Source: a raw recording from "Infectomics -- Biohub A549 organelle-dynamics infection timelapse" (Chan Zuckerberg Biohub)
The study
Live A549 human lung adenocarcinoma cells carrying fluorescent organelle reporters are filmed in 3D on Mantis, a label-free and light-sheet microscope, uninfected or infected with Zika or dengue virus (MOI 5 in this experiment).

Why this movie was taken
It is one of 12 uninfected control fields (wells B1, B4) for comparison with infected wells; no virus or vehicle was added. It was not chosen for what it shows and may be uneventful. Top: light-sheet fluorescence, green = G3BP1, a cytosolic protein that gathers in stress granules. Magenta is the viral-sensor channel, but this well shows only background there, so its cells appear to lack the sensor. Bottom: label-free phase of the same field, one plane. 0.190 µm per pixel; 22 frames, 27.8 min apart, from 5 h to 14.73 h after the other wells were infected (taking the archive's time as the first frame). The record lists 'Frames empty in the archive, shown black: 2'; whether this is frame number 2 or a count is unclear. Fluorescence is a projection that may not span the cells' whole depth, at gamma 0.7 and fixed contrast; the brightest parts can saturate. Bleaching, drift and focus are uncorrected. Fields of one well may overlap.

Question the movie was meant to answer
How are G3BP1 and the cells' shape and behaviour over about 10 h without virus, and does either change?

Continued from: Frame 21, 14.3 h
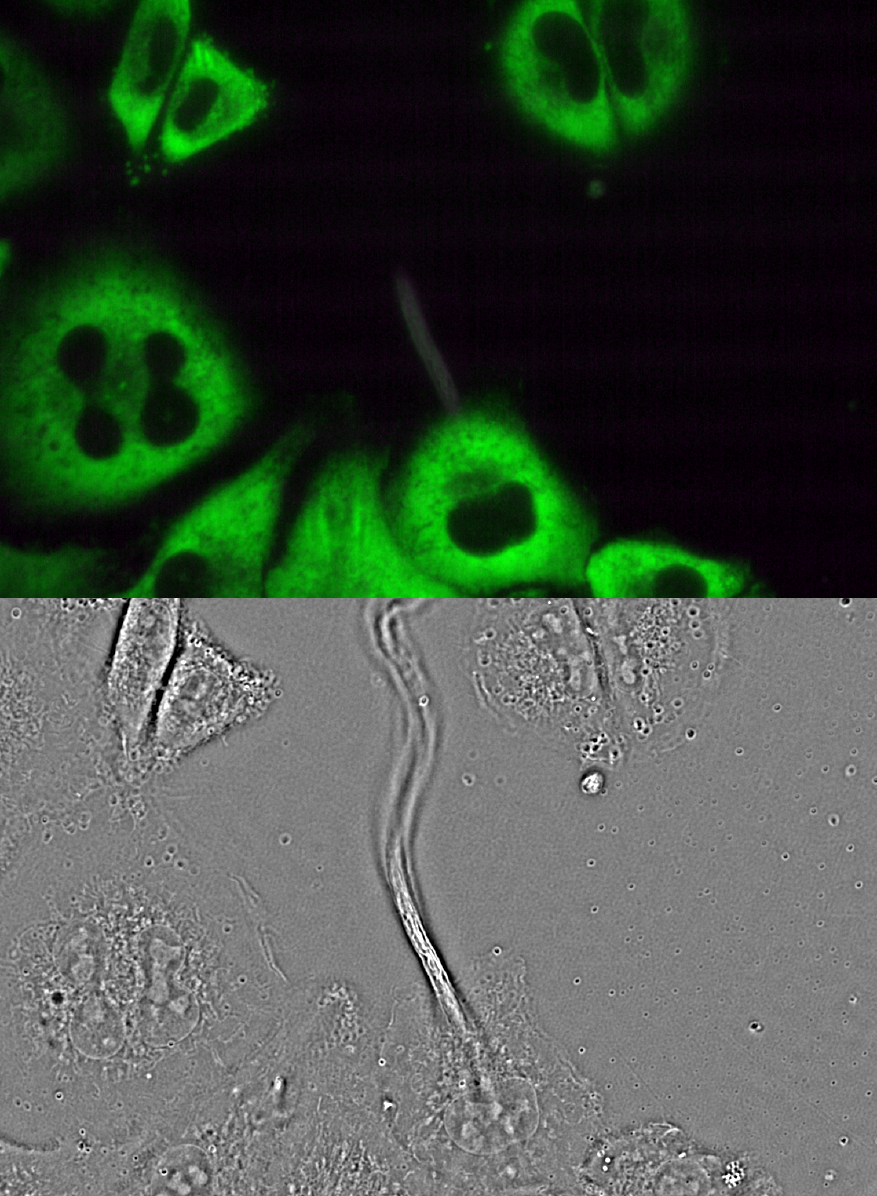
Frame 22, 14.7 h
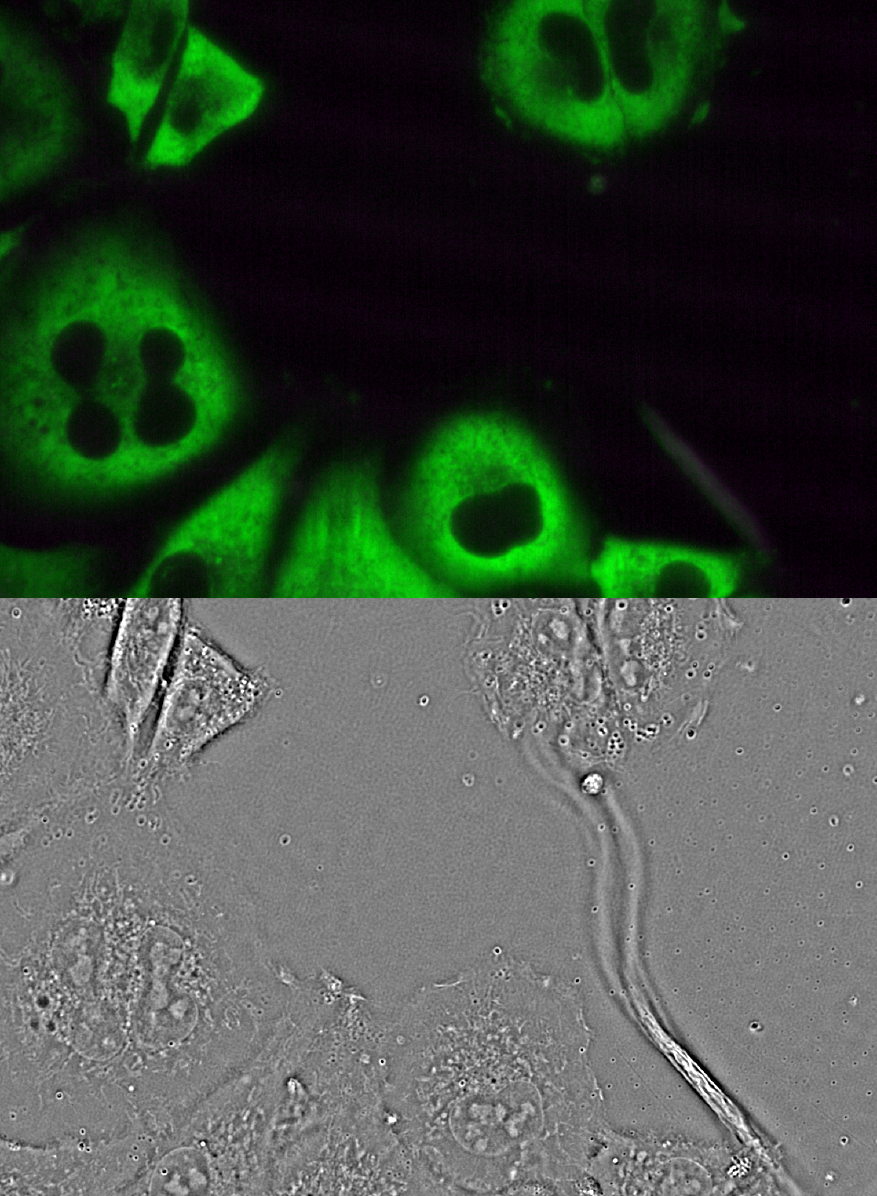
The cells end the movie as they began, with G3BP1 dispersed in the cytosol and no stress-granule response. The newest daughters are still compact and angular, but the dots around their outer edges have gone and their margins are smoother. This supports short-lived blebs or retraction remnants, probably resorbed or lost as the cortex settled after division. The older daughters press together along most of their seam, while small G3BP1-containing flaps at their outer margins suggest renewed ruffling.

The bilobed cell broadens its pointed lamella into a rounder, ruffled front, and its nucleus stays bilobed. The four-nucleus cell keeps its paired nuclei and faint central specks, which have not grown into granules over almost 10 h. The fibre has jumped across the open substrate, confirming that it is loose.

Without virus, then, G3BP1's distribution changes visibly only during mitosis, while cell shape changes continually. Granules outside the sampled depth cannot be excluded.

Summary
G3BP1 is an RNA-binding protein that stays dispersed in the cytosol while translation is healthy. In other work, it condenses into stress granules when translation stalls. In these uninfected A549 cells it stays dispersed and out of interphase nuclei from 5.0 to 14.7 h, apart from a few minor specks.

The cells remain active. They extend lamellae, ruffle, retract and lean on neighbours, probably through actin-driven protrusion and actomyosin tension. The compact cell repeatedly extends and withdraws a tail and an opposite ruffle with little net movement. The lower cells close the gap between them by 12.9 h.

Two cells divide. One loses its nucleoli by 9.6 h, rounds by 10.1 h and is two respreading daughters by 10.6 h, with clear oval nuclei by 11.0 h. The compact cell loses its nucleoli by 12.9 h, rounds by 13.3 h and is two daughters by 13.8 h. At rounding, G3BP1 spreads almost throughout each cell, as expected after nuclear envelope breakdown, and is excluded again as nuclei re-form. The four-nucleus cell rearranges its nuclei but does not divide.

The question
This movie answers the question clearly for this field and partly for uninfected cells in general. G3BP1's overall distribution is stable: the cytoplasm is diffusely filled at 5.0, 7.8, 10.6, 12.9 and 14.7 h, and no cell gains a field of granules. It changes clearly only during mitosis, and reversibly (10.1–11.0 h and 12.9–13.8 h). Shape and position change continually, through edge remodelling, neighbours moving in or out, and two divisions.

In a dengue-infected field of the same experiment, single cells briefly carry many bright G3BP1 granules (for example at 9.2, 10.6 and 13.3 h), so this reporter and imaging can show them. Granules outside the sampled depth, or formed and dissolved within a 28-minute interval, could still be missed. Brightness cannot be read as G3BP1 amount: summed signal falls to a half or a third when cells round and returns when they respread, and the image background drops after 10.6 h here and in the other wells checked.

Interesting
1. The four-nucleus cell rearranges its nuclear profiles from an arc into a ring around a G3BP1-poor, speck-bearing centre, then into two dumbbells. Nucleolar material runs through the waist of one dumbbell, so the cell probably holds fewer than four separate nuclei. Shared centrosomes and Golgi could organise them. The movement is clear; the cause is a guess. A DNA and lamin stain in 3D would count them; centrosome, Golgi and microtubule markers, with brief nocodazole, would test the cause.

2. The bilobed nucleus changes orientation between 7.8 and 14.7 h with its lobes together. One continuous phase outline encloses both lobes, so I am fairly sure it is a single indented nucleus. A lamin stain in 3D would confirm it; dynein or actin inhibition would test what turns it.

3. The older daughters, apart at 10.6 h, touch by 11.0 h and press together until 14.7 h despite open substrate. Cell–cell adhesion or an unsevered midbody bridge could hold them. The closing seam is clear, the mechanism unknown. Imaging E-cadherin and a midbody marker, with cadherin blockade, would separate these explanations.

